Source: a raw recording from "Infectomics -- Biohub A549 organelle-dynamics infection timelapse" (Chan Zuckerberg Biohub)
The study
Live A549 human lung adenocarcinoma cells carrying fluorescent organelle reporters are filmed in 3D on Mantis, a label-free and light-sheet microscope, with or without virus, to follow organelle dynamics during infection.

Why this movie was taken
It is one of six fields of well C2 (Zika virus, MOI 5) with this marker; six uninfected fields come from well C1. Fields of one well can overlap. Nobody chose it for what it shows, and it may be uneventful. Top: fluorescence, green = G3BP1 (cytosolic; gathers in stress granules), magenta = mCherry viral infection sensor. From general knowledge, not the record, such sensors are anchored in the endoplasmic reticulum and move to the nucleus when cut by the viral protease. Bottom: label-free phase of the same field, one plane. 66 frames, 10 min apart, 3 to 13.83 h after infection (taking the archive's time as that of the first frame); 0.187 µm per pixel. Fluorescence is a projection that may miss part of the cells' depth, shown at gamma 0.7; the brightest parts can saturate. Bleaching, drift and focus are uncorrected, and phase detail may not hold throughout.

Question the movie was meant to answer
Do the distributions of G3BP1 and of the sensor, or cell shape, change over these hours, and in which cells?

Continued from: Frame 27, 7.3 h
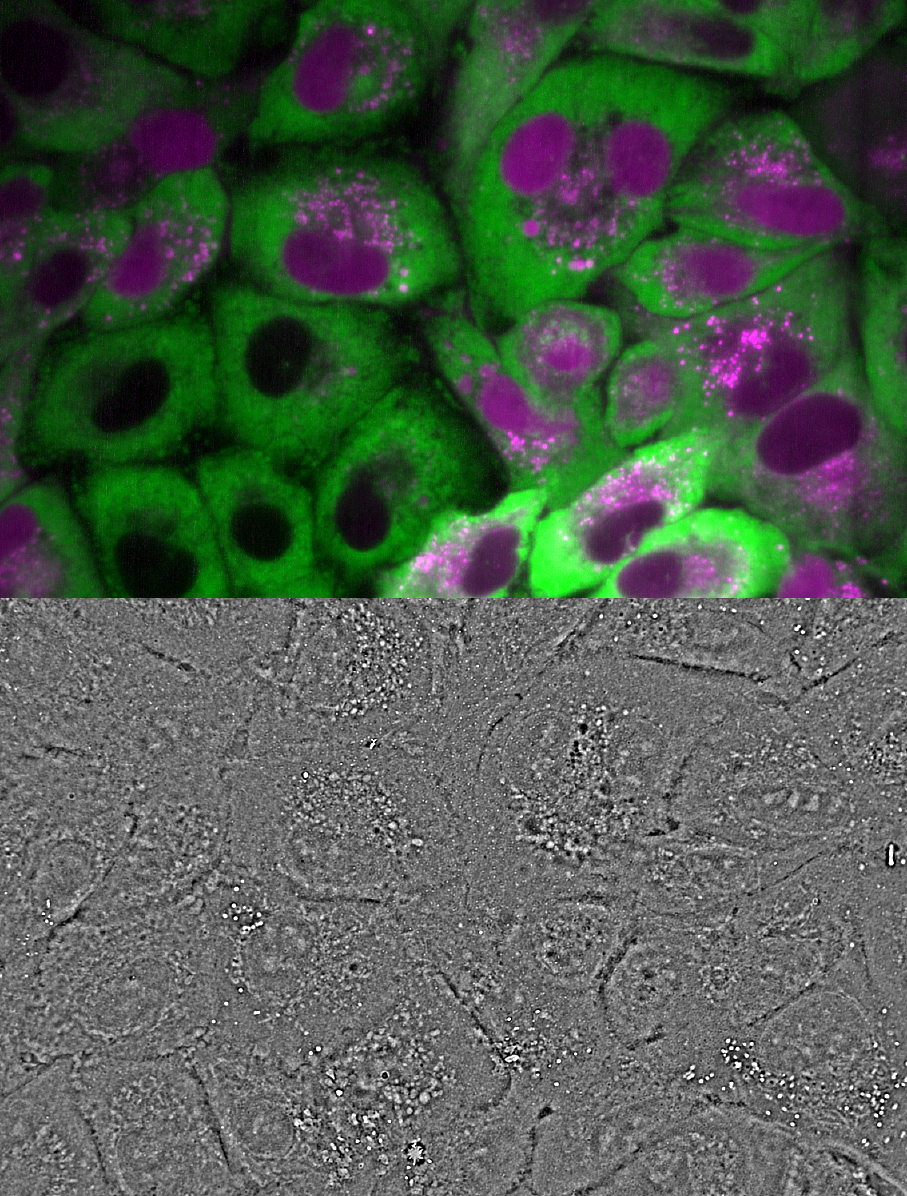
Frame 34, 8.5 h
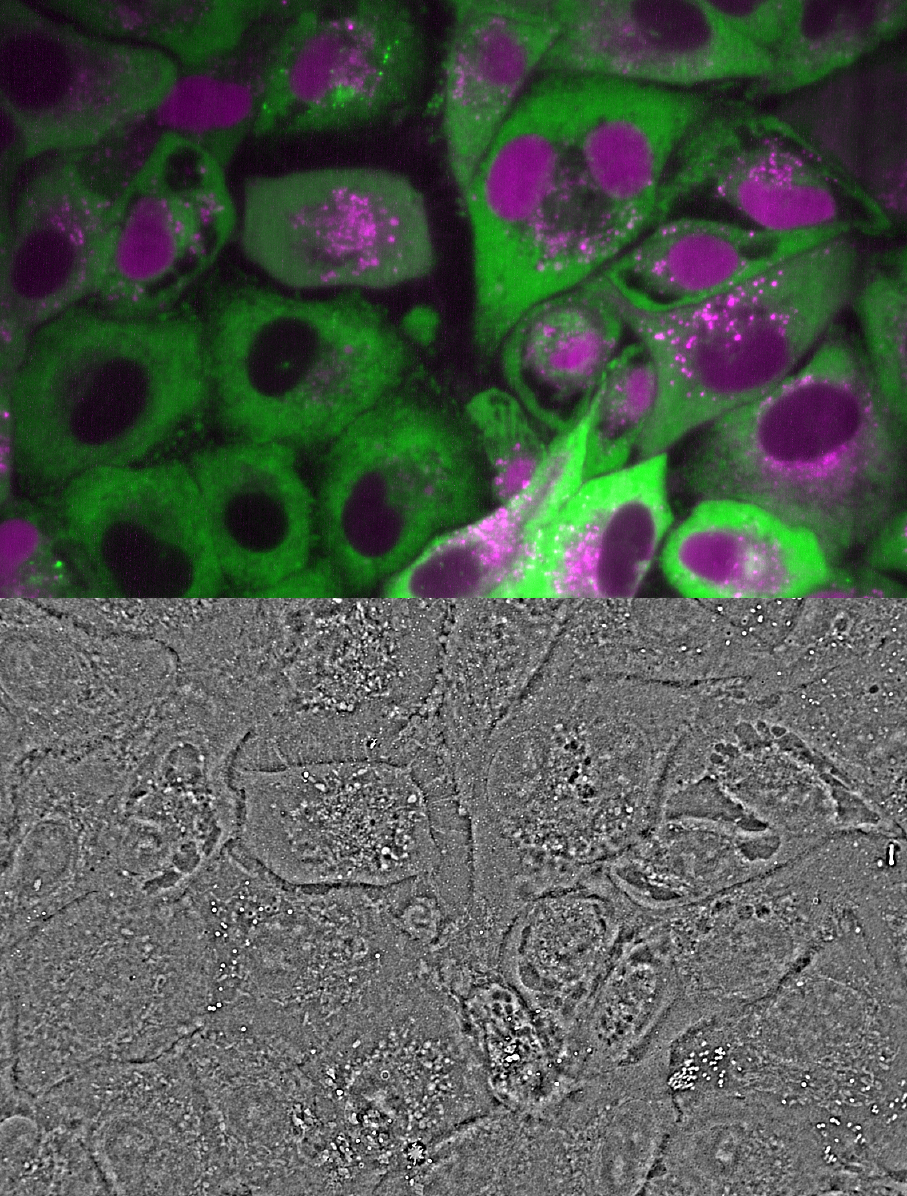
Cells whose nuclei have filled with sensor now vacuolate, the first shape change that tracks the reporter. Around 7.7-8.2 h, large spaces excluding G3BP1 open in the upper cell, the left-hand cell, the right-hand pair and the recent daughters, leaving cytoplasm as a rim or strands. Nuclear sensor has risen in these cells, and the low-sensor cells with flat nuclei stay intact. Zika is known to produce ER-derived vacuoles that precede death (PMC6971992); osmotic or endosomal swelling is also possible. The binucleate cell, one of the brightest, changes little, so the link is imperfect. Sensor also climbs in the right-hand G3BP1-rich cell and, faintly, in one low-sensor nucleus beside the G3BP1-rich cells.

The narrow cell below the daughters collapses into a compact, granular body by 8.5 h, which is probably death, while a G3BP1-rich neighbour extends into the space. The large cell left of the binucleate one abruptly retracts between 8.3 and 8.5 h, dims in G3BP1 and loses its nuclear outline. Its smooth edge and lack of blebs favour mitotic rounding, though membrane leakage is not excluded.

Bright G3BP1 specks in the vacuolated upper cell are candidate stress granules, or cytoplasm pinched between vacuoles; other cells remain largely diffuse.

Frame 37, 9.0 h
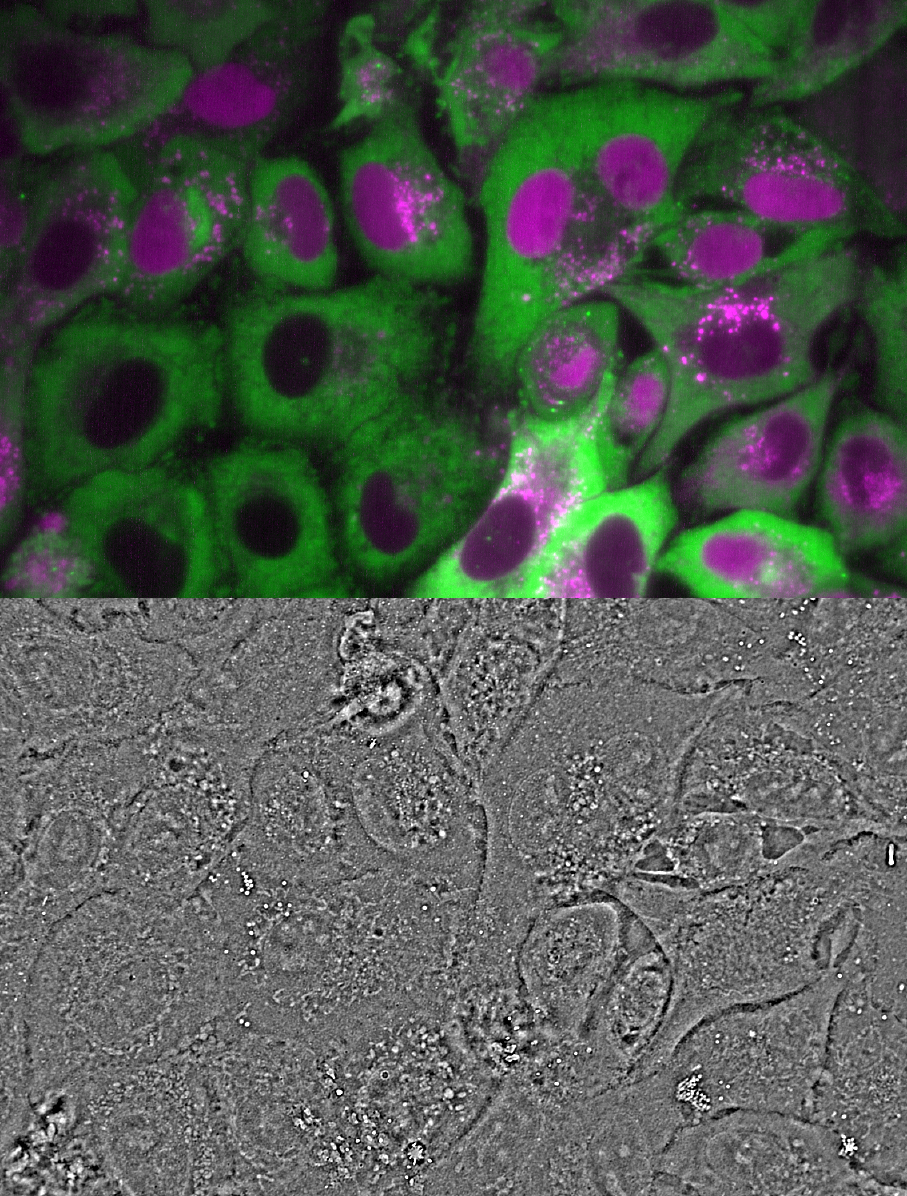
Two fates now run side by side: some cells divide while others die. The large cell that retracted was in mitosis: it splits into two rounded bodies tethered by retraction fibres at 8.7 h, and both daughters have sensor-filled nuclei by 9.0 h, so a cell with rising nuclear sensor can still divide. A spread cell at lower right, whose nuclear sensor never rose, rounds up with a plate-like gap at 8.8 h and has divided by 9.0 h.

The vacuolated upper cell with G3BP1 specks shrivels by 8.8 h and loses its nuclear outline, and a cell at the lower-left corner becomes granular debris. The narrow cell's remains disperse, confirming its death. All three had bright nuclear sensor before dying, which fits viral cytopathic damage without proving it.

Vacuolation is partly reversible, shrinking in the left-hand cell and right-hand pair. In the left-hand cell G3BP1 gathers into a dense patch beside the nucleus from about 8.7 h, four to five times the surrounding cytoplasm. G3BP1 is found with Zika replication complexes in other cells (PMC6613768), so this may be such a site, or simply thick cytoplasm between vacuoles. The larger crowded daughter gains small peripheral G3BP1 specks at 8.8-9.0 h as its vacuole shrinks; these are better stress-granule candidates, though membrane protrusions could look similar.

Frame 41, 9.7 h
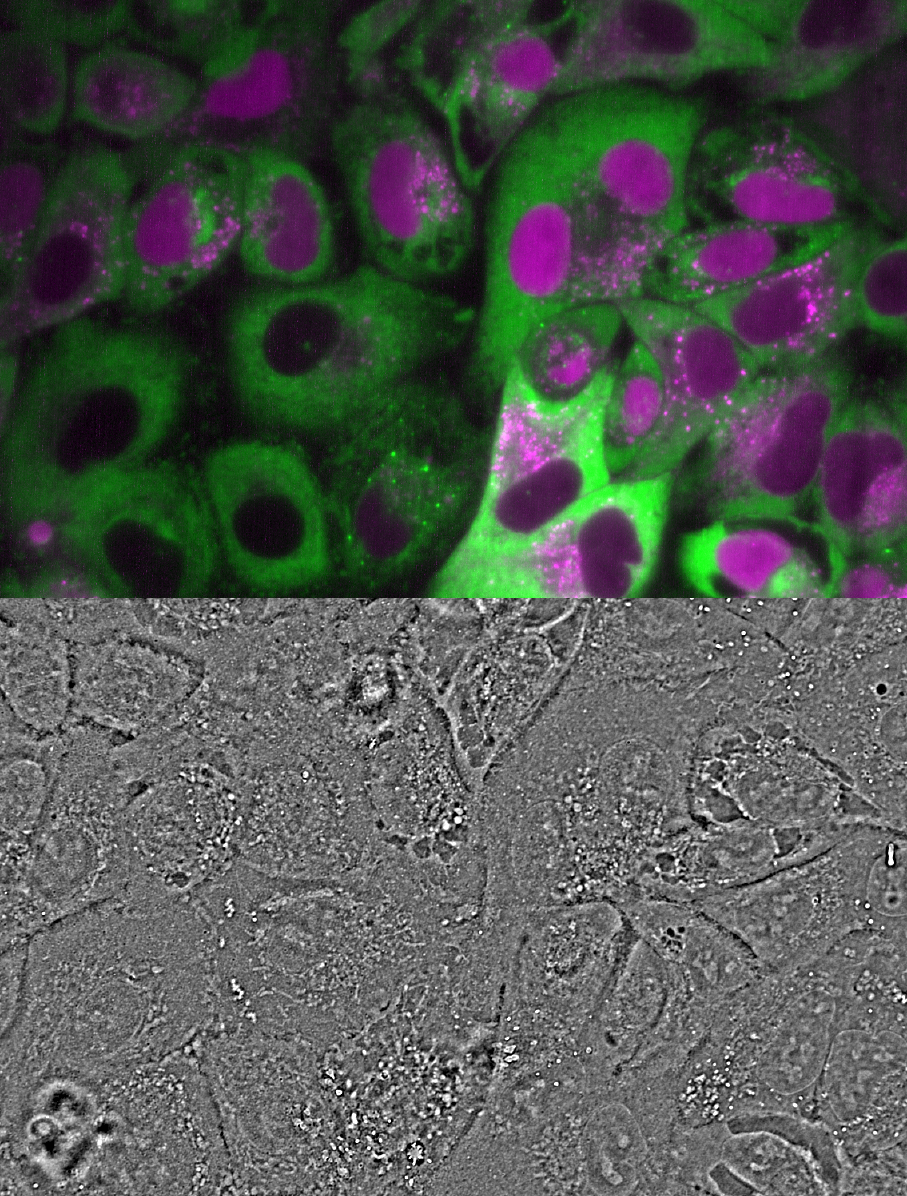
Division, vacuolation and a possible stress response now occur side by side. The cell with the brightest sensor puncta right of the crowded daughters retracts and loses its nuclear outline at 9.2 h, with its puncta split into two arcs. By 9.3 h it has two daughters, which spread by 9.7 h. A dim-nucleus cell at upper left also rounds up at 9.5 h and is two cells by 9.7 h.

Vacuoles reopen in the right-hand pair and appear in the cell left of the binucleate one, both with bright nuclei. The right-hand G3BP1-rich cell at the lower edge now has a bright nucleus too, about twice its 7.3 h level, and a G3BP1-free crescent widens around it; its two G3BP1-rich neighbours keep dim nuclei and intact cytoplasm. Vacuoles thus appear mainly in reporter-positive cells, which favours a viral cause over general osmotic swelling.

A low-sensor cell beside the G3BP1-rich cells gains scattered G3BP1 specks from 9.2-9.3 h, persisting and brightening to 9.7 h. Many lie inside its cytoplasm, making them the best stress-granule candidates so far. This cell is faint but not silent: its nucleus is about three times brighter in sensor than at 6.5 h or before, while its neighbours stay dark. The crowded daughter's specks stay few, and the upper cell's remains lose fluorescence, supporting death.

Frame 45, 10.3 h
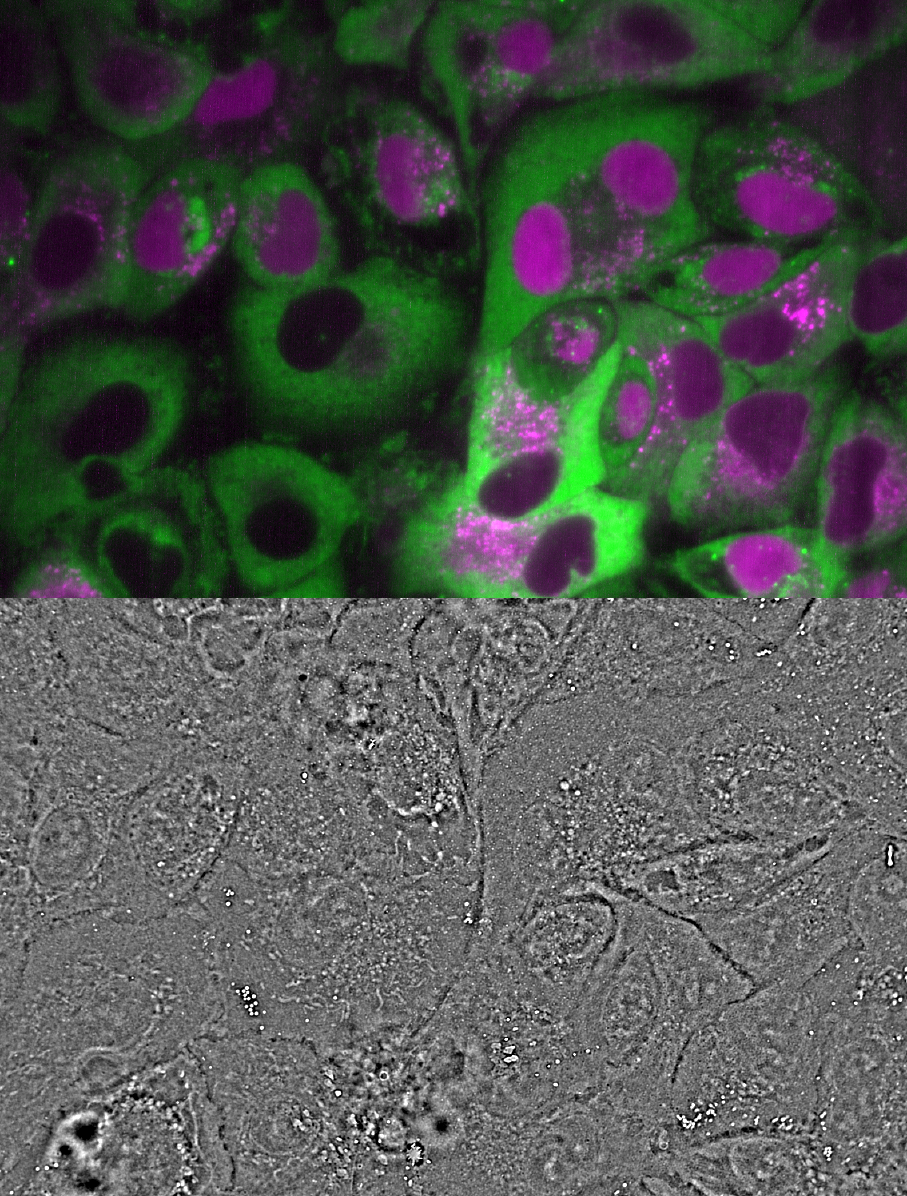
The low-sensor cell with the scattered G3BP1 specks dies. The specks persist to 10.0 h as its nucleus shrinks and its cytoplasm dims. By 10.2 h it has retracted, and by 10.3 h its G3BP1 is almost gone and coarse granular remains lie where it stood. Its faint sensor had already moved into the nucleus, so this death follows the pattern of reporter-positive cells rather than breaking it. The specks could be stress granules formed late in infection, or condensates in a failing cell.

Vacuolation continues. In the cell left of the binucleate one, a G3BP1-free space expands below the nucleus, leaving a thin, ragged rim. By 10.3 h, rounded spaces also indent two low-sensor cells at lower left. Their nuclei show no measurable sensor, but so little reporter is present that infection cannot be excluded, and an osmotic or endosomal cause remains possible there.

Vacuoles shrink in the right-hand pair and the right-hand G3BP1-rich cell, and both retain or gain G3BP1 puncta as they recover. That recurring sequence could be mild stress-granule assembly or cytoplasm trapped between collapsing membranes. Nuclear sensor stays high in these cells and in the binucleate cell, and low in the migrating G3BP1-rich pair.

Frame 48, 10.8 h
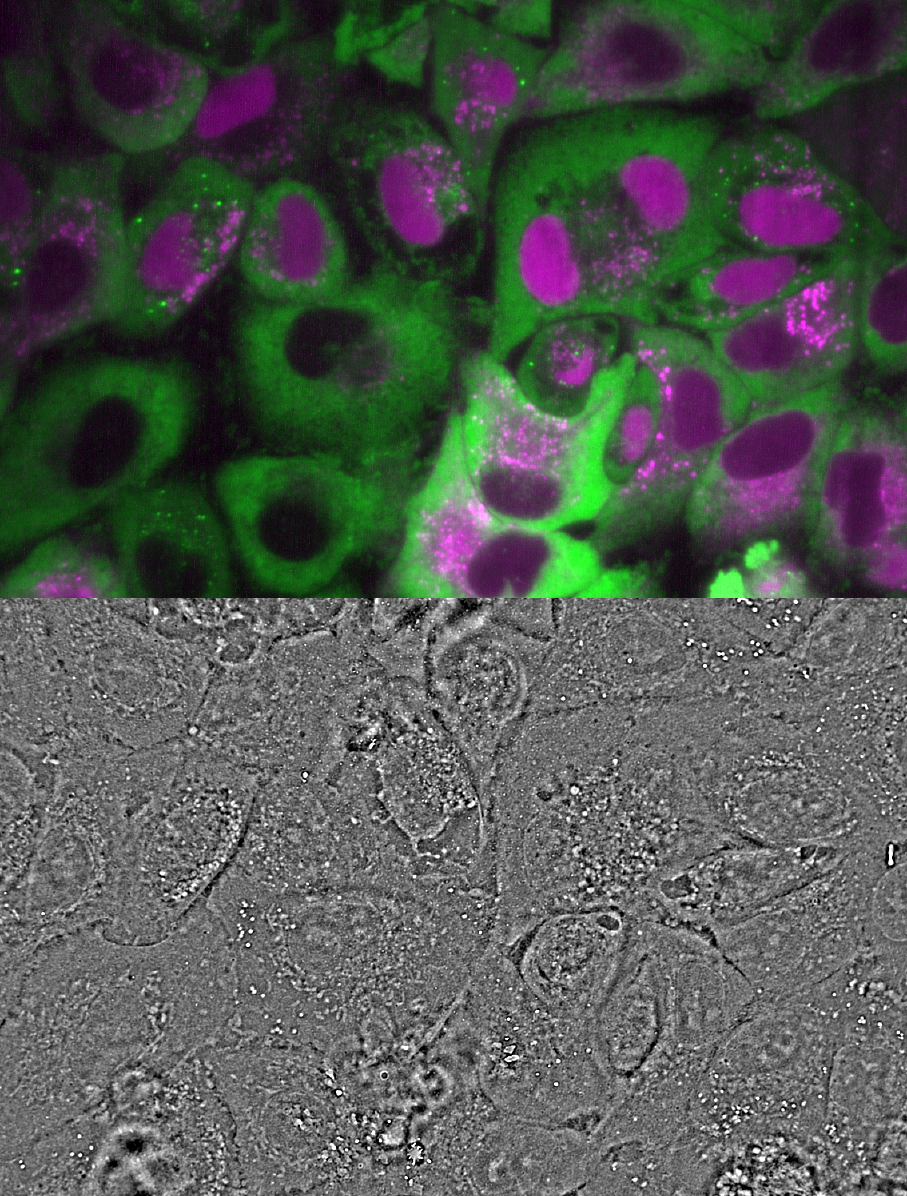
The right-hand G3BP1-rich cell at the lower edge is probably dying by blebbing. By 10.5 h it has withdrawn its spread cytoplasm around a shrunken nucleus. The nuclear sensor then fades, and by 10.8 h bright G3BP1 lobes surround a dim centre on a coarse, granular body. Actomyosin contraction squeezing cytoplasm into blebs would explain this, and no plate or daughters are visible. This cell has passed through the whole sequence: nuclear sensor rise, vacuolation, puncta and death, whereas its two G3BP1-rich neighbours with dim nuclei remain spread.

Vacuoles collapse in the left-hand sensor-positive cell and in two low-sensor cells at lower left. The left-hand cell and the lower of the two low-sensor cells then show discrete, scattered G3BP1 puncta. With the spaces gone, trapped cytoplasm explains them less well, so stress granules after infection or membrane stress gain ground.

A G3BP1-rich cell increasingly cups the crowded larger daughter, which has rounded and lies beside a dark gap. That could be early cell-in-cell engulfment or simple overlap. Nuclear sensor remains high in the left-hand, binucleate and right-hand cells.

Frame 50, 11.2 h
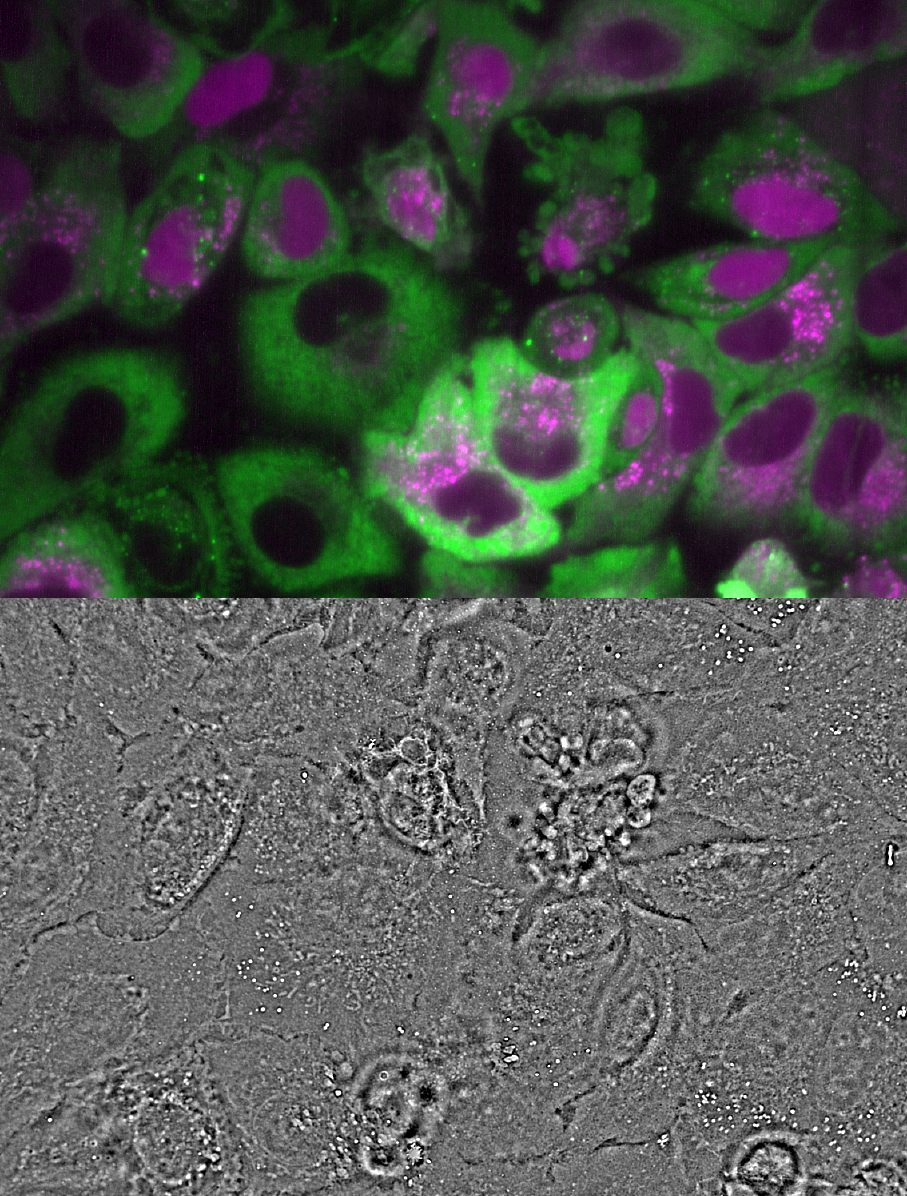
The binucleate cell dies abruptly, probably by apoptosis. At 11.0 h it has small vacuoles but is still spread, with both nuclei full of sensor. Ten minutes later it has contracted into a coarse body ringed by G3BP1-filled blebs, with only a compact, uneven sensor remnant where the nuclei were. Widespread blebbing without a plate favours death over mitosis. Its left neighbour vacuolates again at 11.0 h, then shrinks around an irregular, mottled nucleus, so it is probably dying too. Nuclear sensor in the binucleate cell had climbed to four or five times its level at 5.5 h and its cytoplasm had lost sensor, so death follows hours of probable protease activity rather than a last-minute surge.

The lower-left low-sensor cell keeps its G3BP1 puncta while its cytoplasm dims and hollows, resembling the earlier puncta-bearing cell before it died, so these puncta may mark failing cells rather than adaptive stress granules. The left-hand cell's vacuoles partly reopen and its puncta thin out.

The crowded daughter stays rounded but emerges from its G3BP1-rich neighbour's cup as the dark gap closes, weakening my engulfment suggestion.

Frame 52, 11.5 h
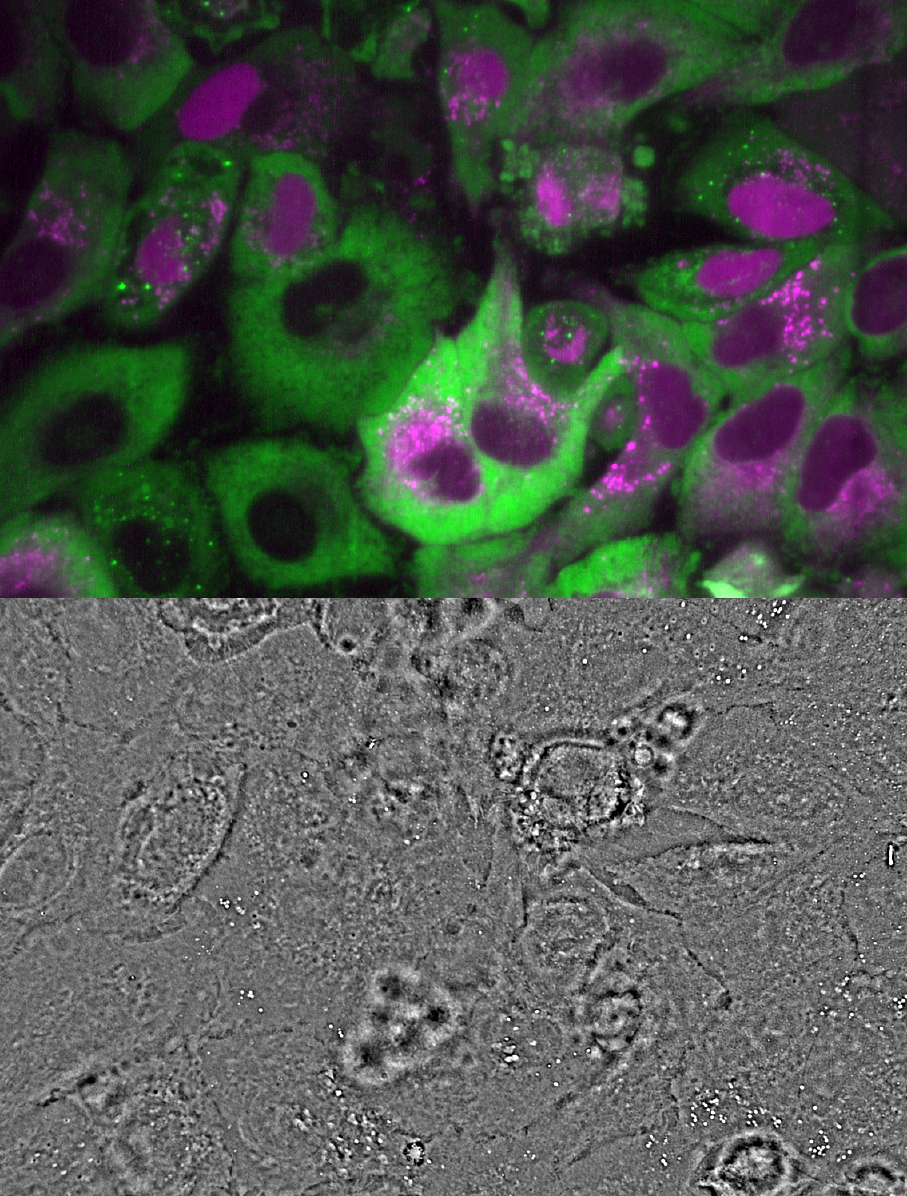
Death spreads while surviving cells move into the space it opens. The binucleate cell's left neighbour loses nearly all its fluorescence by 11.3 h, which fits rupture or detachment and supports my reading that it was dying. The binucleate cell pulls its blebs into a compact mass by 11.5 h. Two separate sensor remnants, probably its two collapsed nuclei, could mimic division, but persistent blebs still favour apoptosis. One of the G3BP1-rich pair, whose nucleus is still dim in sensor, sends a tapering process toward this gap within 20 min.

The smaller crowded daughter also seems to be failing: its sensor-filled nucleus shrinks to a faint spot and its body turns granular in phase. Its larger sister stays round, with an uneven, crescent-like sensor signal.

The lower-left low-sensor cell refills its hollowed cytoplasm while keeping its G3BP1 puncta, so puncta need not mean imminent death. Puncta also become clearer in the upper-right cell, whose nucleus has been bright since about 8 h, supporting stress granules in reporter-positive cells. In the left-hand cell, G3BP1 forms coarser clumps around reopened vacuoles and the nucleus shrinks, perhaps approaching death.

